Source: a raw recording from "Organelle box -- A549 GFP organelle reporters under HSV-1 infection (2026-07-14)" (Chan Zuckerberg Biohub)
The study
Live human A549 lung adenocarcinoma cells, each well carrying one GFP-tagged organelle marker, are left uninfected or given mCherry-tagged herpes simplex virus 1 (MOI 3) and imaged on a spinning-disk confocal every 3 h. The collection allows organelle patterns to be compared with and without infection.

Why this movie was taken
It is one field of the uninfected control, well B3 (18 control and 32 infected fields with this marker). Top left: GFP labelled ATG101 (autophagosome formation sites), but the name is doubtful; the pattern matches EDC4 (P-bodies) on other plates, so lines may have been swapped. Top right: label-free phase, one plane. Bottom left: viral mCherry channel, one plane; no virus was added here. Bottom right: Hoechst (DNA), one plane. Seven frames, 0 to 18 h, timed from virus addition to the infected wells; 0.351 µm per pixel. GFP is a maximum projection that may not span the whole cell depth. Fluorescence is reduced in size, with gamma 0.7 and fixed contrast; bright parts may saturate. Bleaching, drift and focus are uncorrected. Cells can move, divide or detach unseen between frames.

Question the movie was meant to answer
Without virus, how do the GFP pattern, cell shape, cell number and nuclei look over 18 h, as a baseline for infected wells?

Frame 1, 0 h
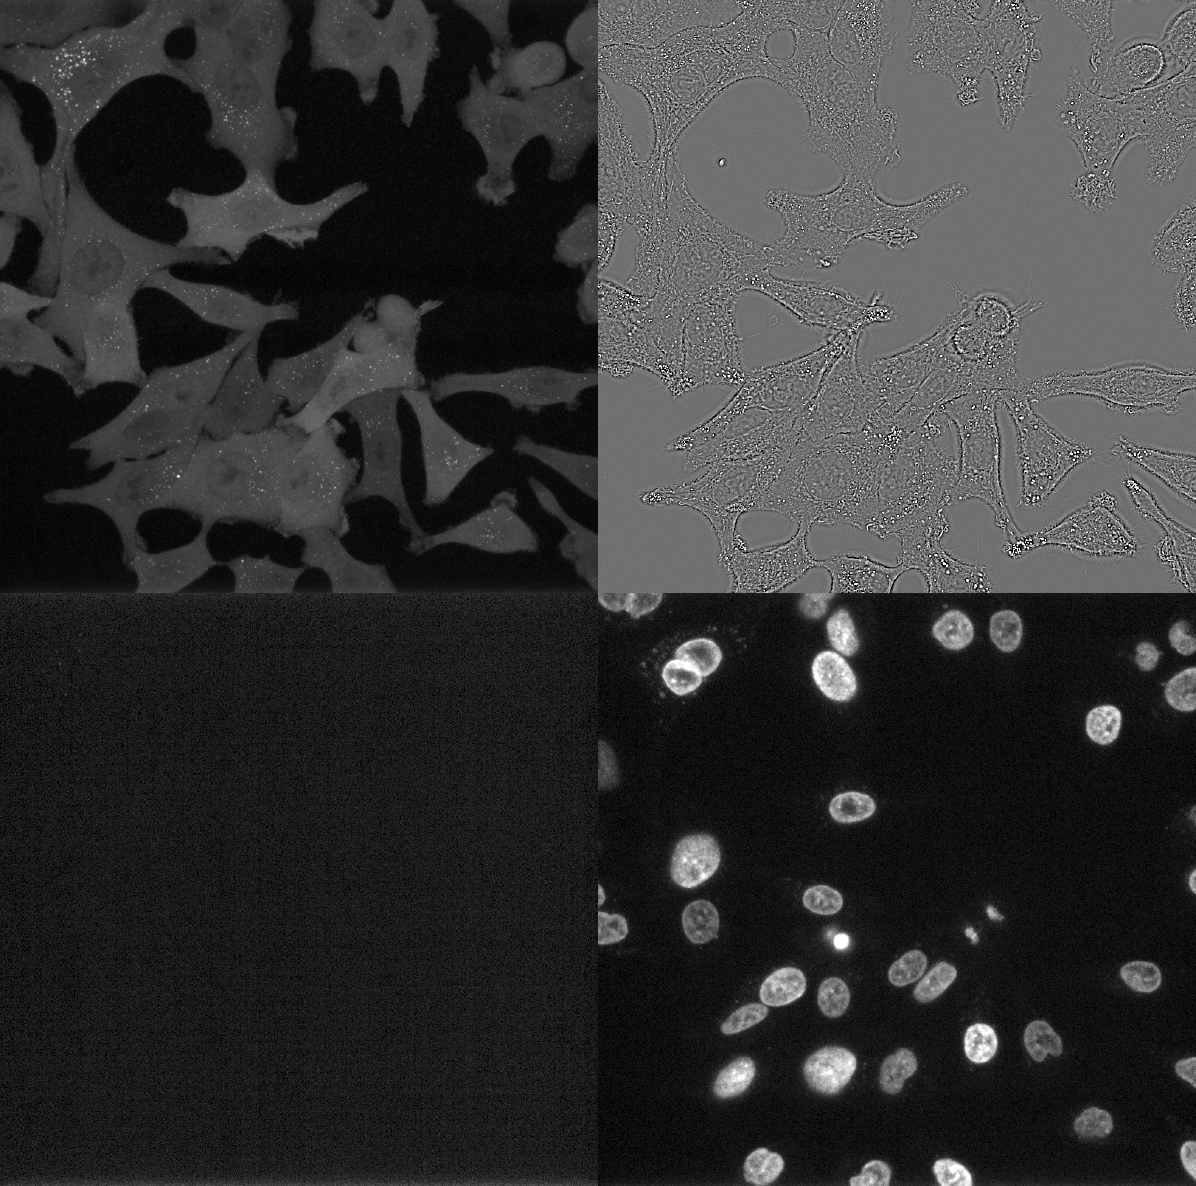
A549 cells, an epithelial-like lung adenocarcinoma line, grow here as a subconfluent layer, spreading, crawling and dividing without virus. Their GFP-tagged protein divides between a diffuse cytosolic pool and small puncta. If the tag is ATG101, part of the ULK1 complex, the puncta would be sites where autophagosomes begin; if it is EDC4, they would be P-bodies, where decapping factors and repressed mRNAs condense. This frame cannot settle which. The 18 h series asks how puncta, shape, number and nuclei drift unaided, so that HSV-1 effects can be told from normal turnover.

At the start the population is healthy and proliferating. Most cells are flat, with broad or tapering protrusions and open gaps around them, and the tagged protein is dimmer over many nuclei. Puncta vary from cell to cell and are most crowded in one cell beside two touching nuclei, perhaps binucleate. Interphase nuclei are mostly smooth ovals with textured chromatin. One cell is finishing mitosis: two small, compact chromosome masses have separated within a rounded pair, consistent with late anaphase or telophase. A very bright, compact DNA body is probably a dying cell's pyknotic remnant, a background loss. The viral channel shows no reporter signal, as expected.

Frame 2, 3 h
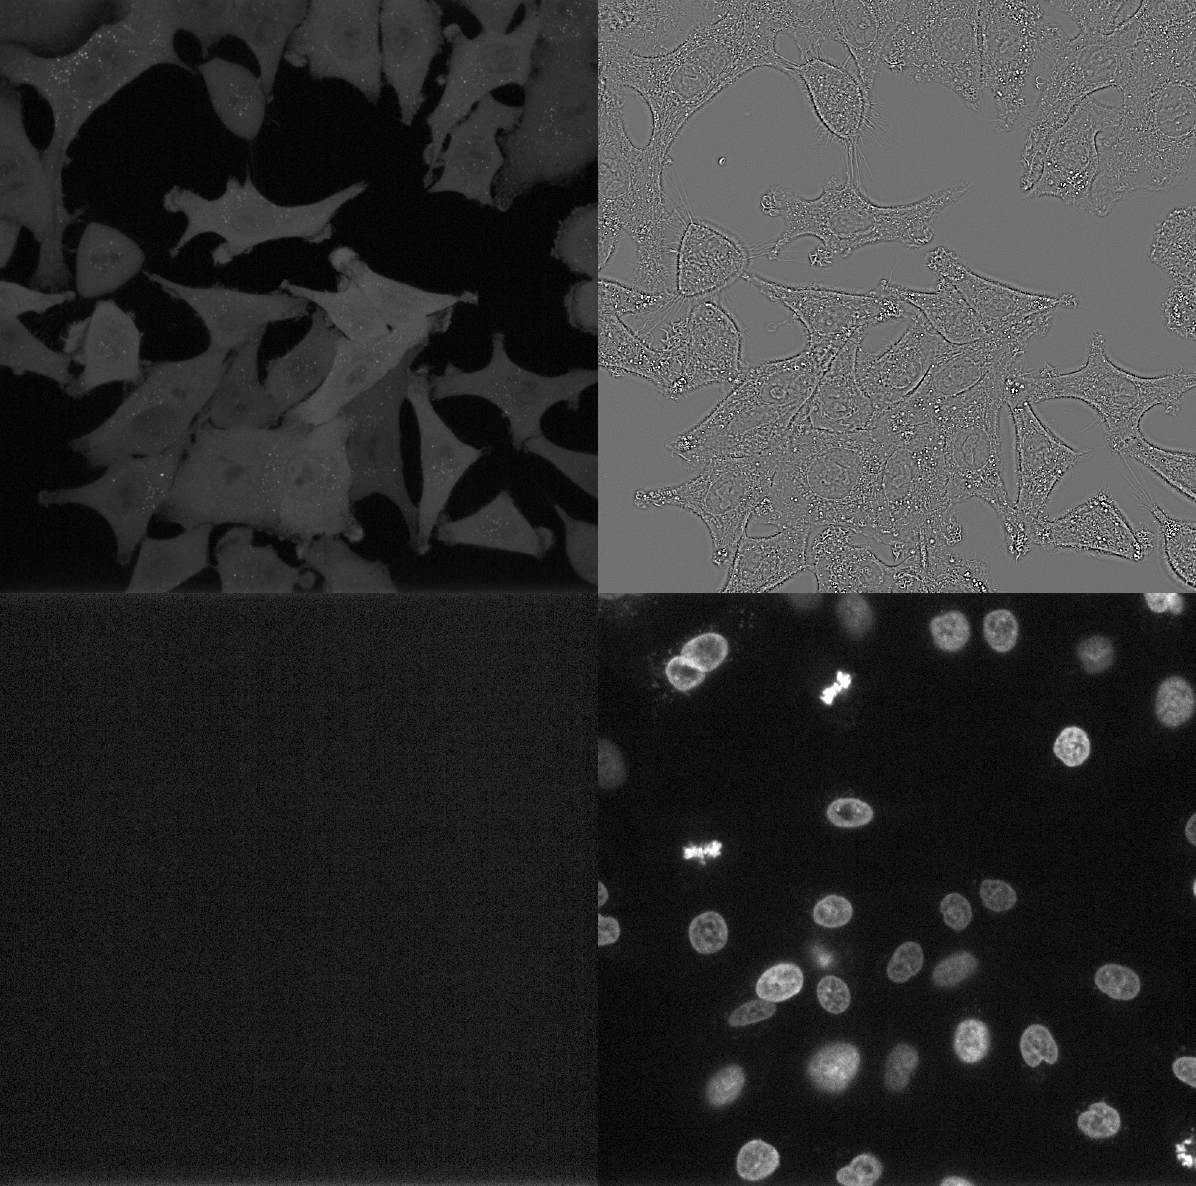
Uninfected cells keep cycling, and this interval catches both entry into and exit from mitosis. Two cells whose nuclei were among the largest at 0 h, consistent with G2, now hold condensed chromosomes in metaphase plates seen edge-on. Their bodies have drawn in and thickened, leaving thin retraction fibres attached to the substrate and neighbours; in other cells such fibres guide respreading (PMC7614879). A third cell at the field's edge has irregular condensed chromosomes, probably prometaphase. The dividing pair has become two daughters with rounded interphase nuclei and flattened, spreading bodies, supporting the earlier telophase reading.

Puncta drop across the whole field: detectable puncta per cell area fall by about half, and the diffuse pool dims by about a quarter. So broad a change may come from bleaching, focus or the cells settling on the microscope, so it is not clear evidence of dissolution. The metaphase cells are not emptier than their neighbours, and one keeps a cluster of bright puncta around its plate. P-bodies of other lines mostly disperse near nuclear envelope breakdown (PMC3534667), so the cluster argues weakly against them, but autophagosomes are also reduced in mitosis (PMC7138195), so the tag stays open. The viral channel stays dark.

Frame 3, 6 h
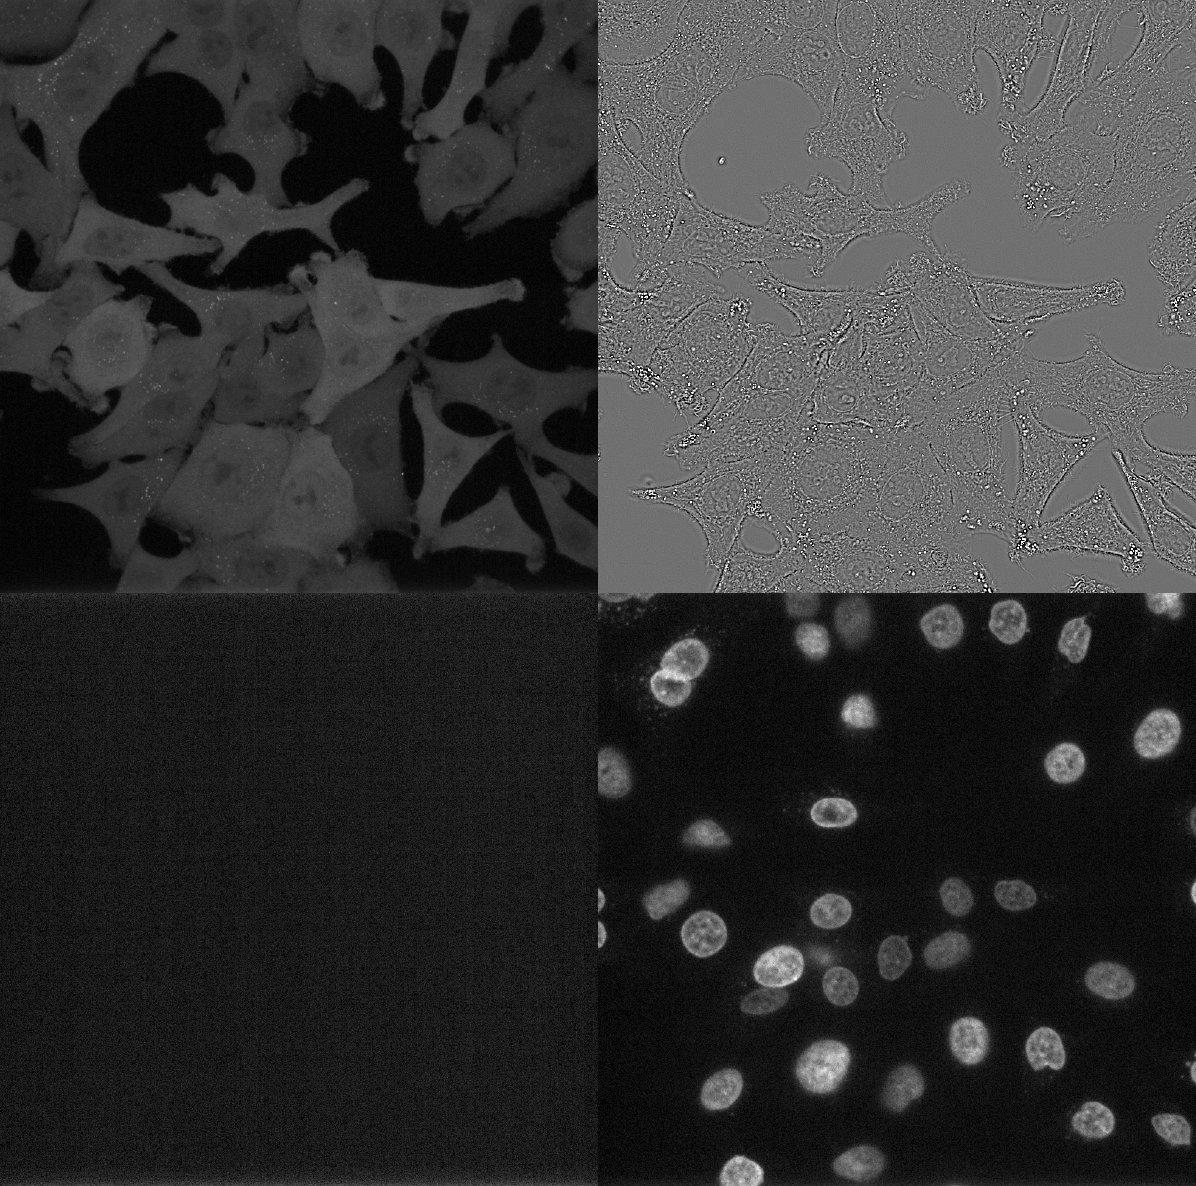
Both cells in metaphase at 3 h have completed division, each giving two daughters that are already back in interphase. Each pair of nuclei lies on opposite sides of the former plate, roughly along the expected spindle axis. Their chromatin has lost its mitotic compaction and the nuclei are still fairly small, as expected in early G1. Anaphase and cytokinesis fell between frames. The prometaphase cell at the edge has probably divided too: one small, angular interphase nucleus lies there, but its sister is not identifiable.

The daughters have reattached and flattened into gaps. One extends a stalk where a retraction fibre had joined its mother to the star-shaped neighbour, which fits guided respreading without proving it. Elsewhere, cells shift and reshape slowly.

Puncta persist in many cells but keep thinning: per cell area they are about a third sparser than at 3 h, and the cell with touching nuclei has lost about half of those it still held. The diffuse pool has meanwhile recovered part of its earlier dimming, so simple bleaching of the whole signal does not explain the loss; focus, spreading or real dissolution remain possible. A few faint puncta are visible in new daughters. The viral channel stays dark.

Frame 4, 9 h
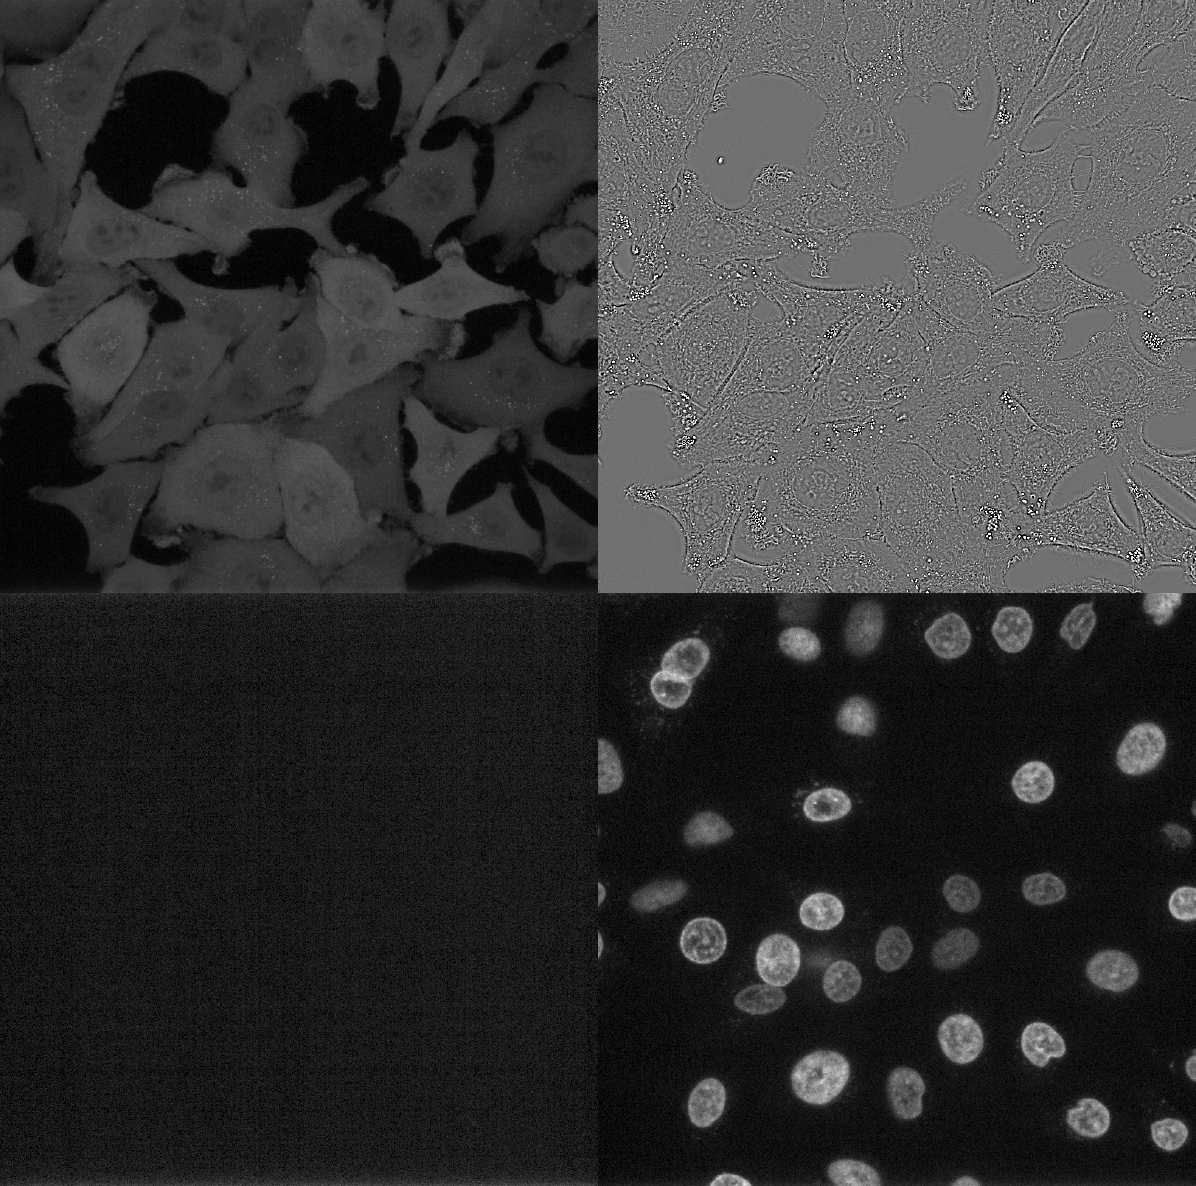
The uninfected cells spend this interval mainly growing and crawling: no mitotic figure is visible, though a brief division could have fallen between frames. All four daughters of the earlier metaphase cells probably remain in G1. The strongest mover is one daughter of the pair that was finishing mitosis at 0 h: its nucleus has advanced about 10 µm into its long trailing arm, and the cell has become a shorter, kite-shaped body. This is what protrusion followed by actomyosin pulling of the nucleus would produce. The daughter reaching toward the star-shaped cell behaves differently, its nucleus nearly still while its stalk widens into a broad sheet. Neighbours also spread into gaps, and the cell-free area falls from about a third of the field to about a quarter.

The oval nucleus of the star-shaped cell still has a dim centre and bright rim, now with clearer Hoechst specks outside it. A large nucleolus could explain the dim centre, and dye in lysosomes or mitochondrial DNA the specks; contamination is not excluded. A bright rim alone is therefore weak evidence of HSV-1 chromatin margination in infected wells.

Puncta persist at a slightly lower density than at 6 h; bleaching or focus may contribute. The viral channel stays dark.

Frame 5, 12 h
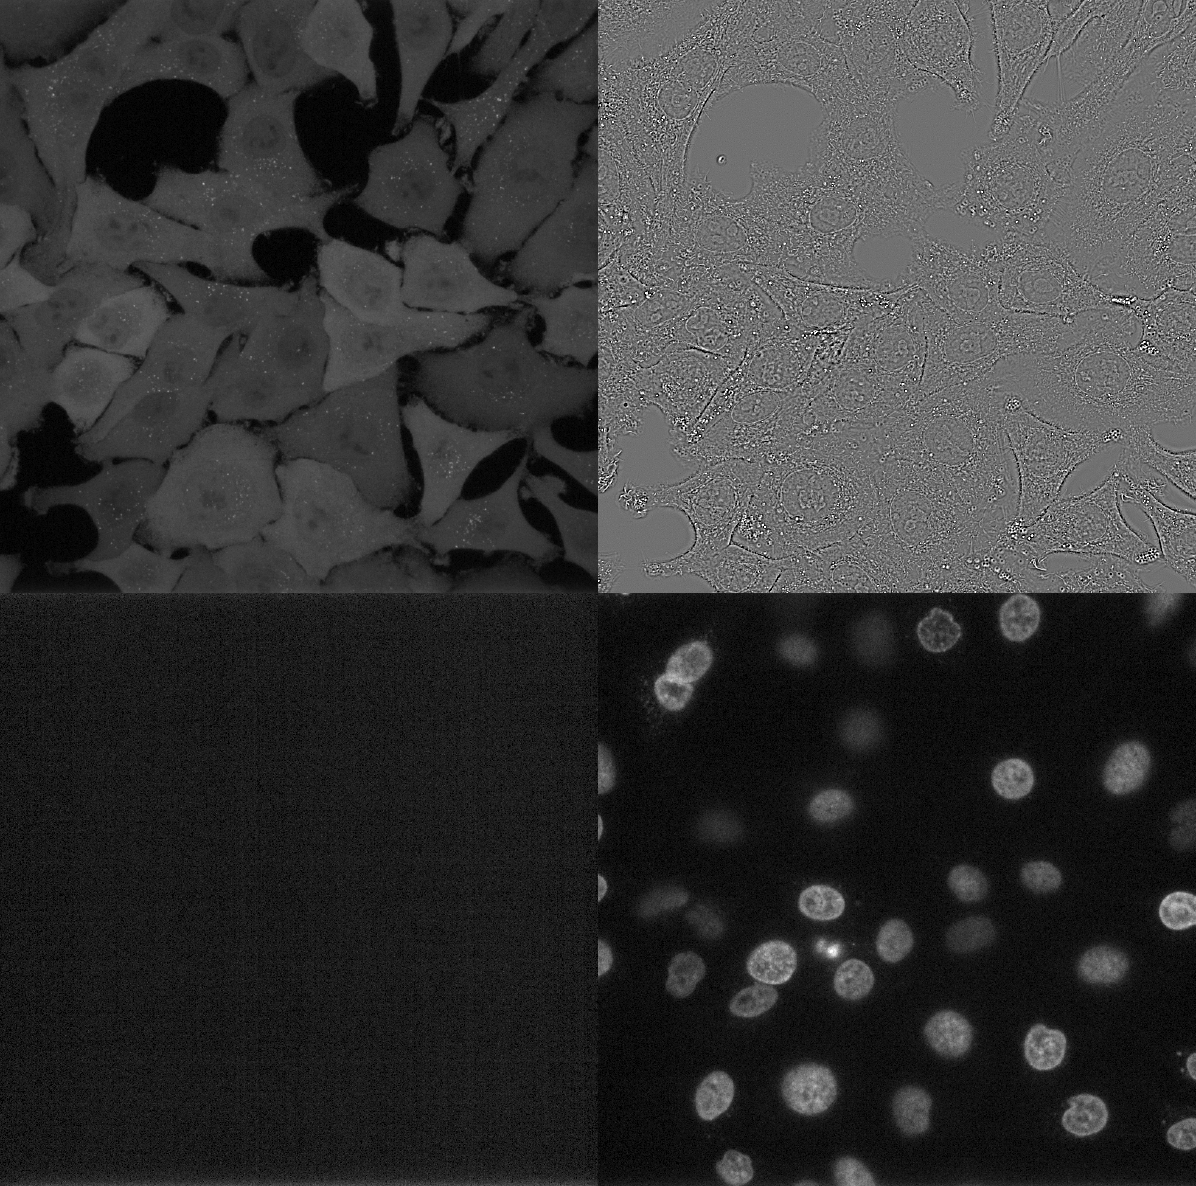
Division resumes in the uninfected layer. The bright, compact cell with a large round nucleus at 9 h has become two similarly bright daughters, already flattening with small interphase nuclei. Its coarse chromatin may therefore have been late G2 or early prophase. At the right edge, a cell that was drawn in and ruffled at 9 h, with small, dim DNA, has given way to a broad flat cell holding two touching dim nuclei; this may be a binucleate cell crawling into view, and a recent division is not shown. Near the top, one nucleus has become jagged and speckled as its cell narrows; prophase or a wrinkled envelope could explain this.

The star-shaped cell has broadened and its long process is thinner and ragged, but it still reaches nearly as far, toward a neighbour that has spread to meet it. Cells around several gaps have smooth, concave edges, probably under actomyosin tension.

Puncta rebound to about one and a half times their 9 h density, most visibly in the star-shaped cell and its neighbours. Many nuclei blur in the same frame, and the star-shaped cell's bright rim and specks are lost, so a focal shift may have brought more puncta into view. Part of the earlier decline may likewise be optical. The lobed DNA body is probably the remnant seen at 0 h, since a blur has stayed near that place throughout. The viral channel stays dark.

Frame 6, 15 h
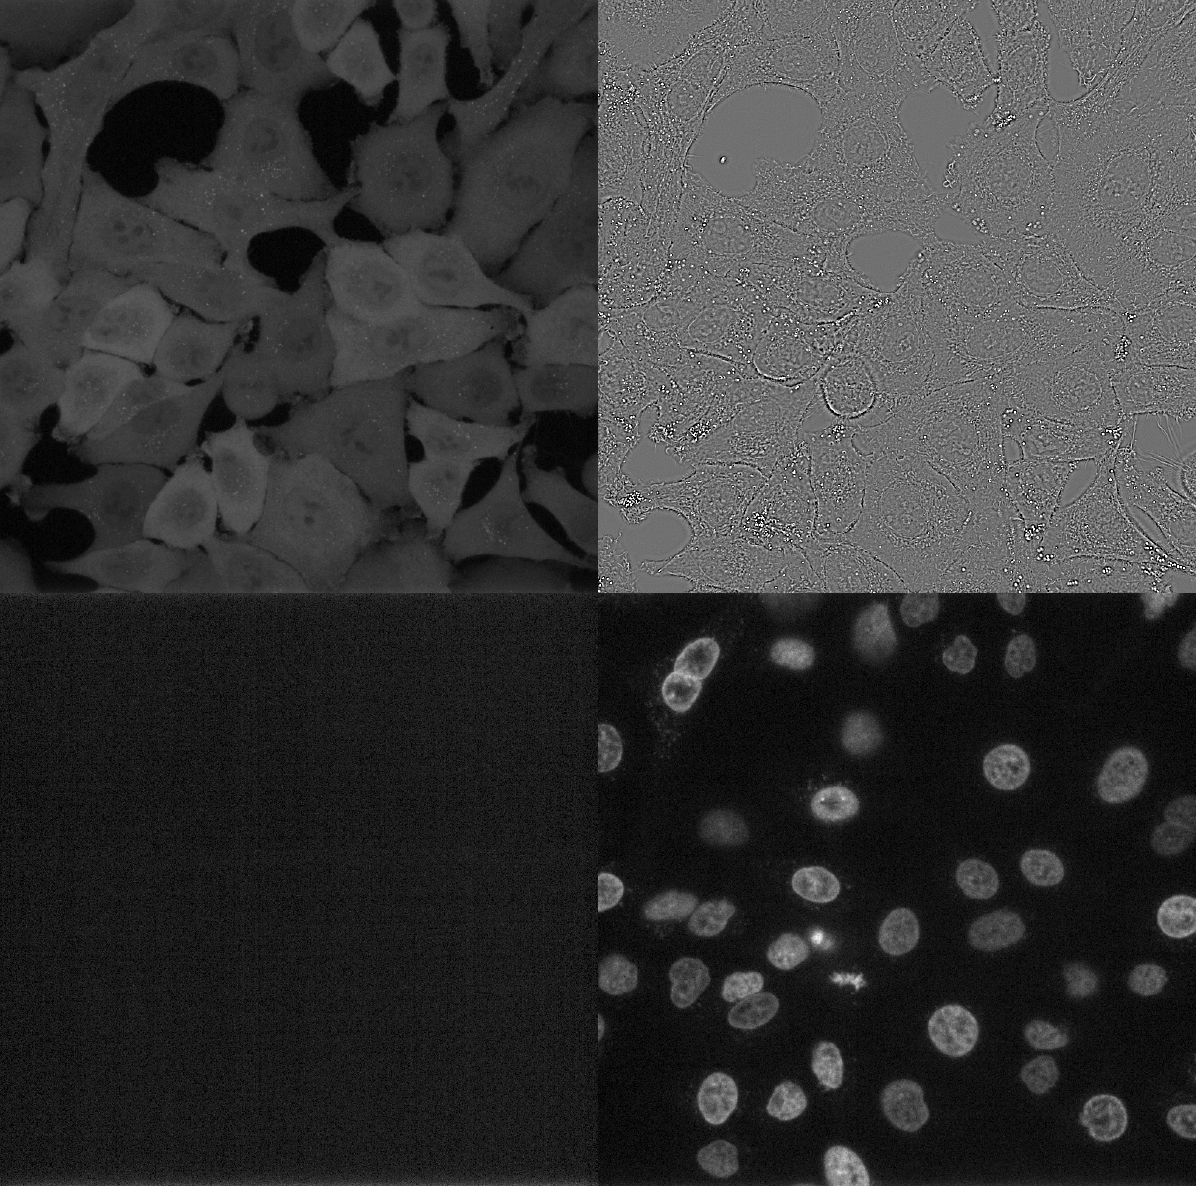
The uninfected layer goes through a burst of division: six mothers have probably divided since 12 h, their nuclei replaced by pairs of smaller interphase nuclei. The large lower cell is clearest, now two compact daughters with a brighter, more concentrated cytosolic pool. The jagged nucleus near the top has also been replaced by smaller nuclei in two similar cells, favouring prophase over a wrinkled envelope. Another cell, with a round interphase nucleus at 12 h, now holds a metaphase plate in a rounded body. A second cell, at the right edge, has rounded on fanned retraction fibres, probably in mitosis, though its DNA is not visible. Chance clustering could explain the burst without synchrony.

Puncta fall to about half their 12 h density. They are sparse or faint in most new daughters, but fainter elsewhere too, so mitotic loss cannot be separated from focus or bleaching. The touching nuclei still show the bright rims, dim centres and surrounding Hoechst specks they have had since 0 h, so here this pattern is a lasting trait of one uninfected cell and not a new change. The viral channel stays dark.

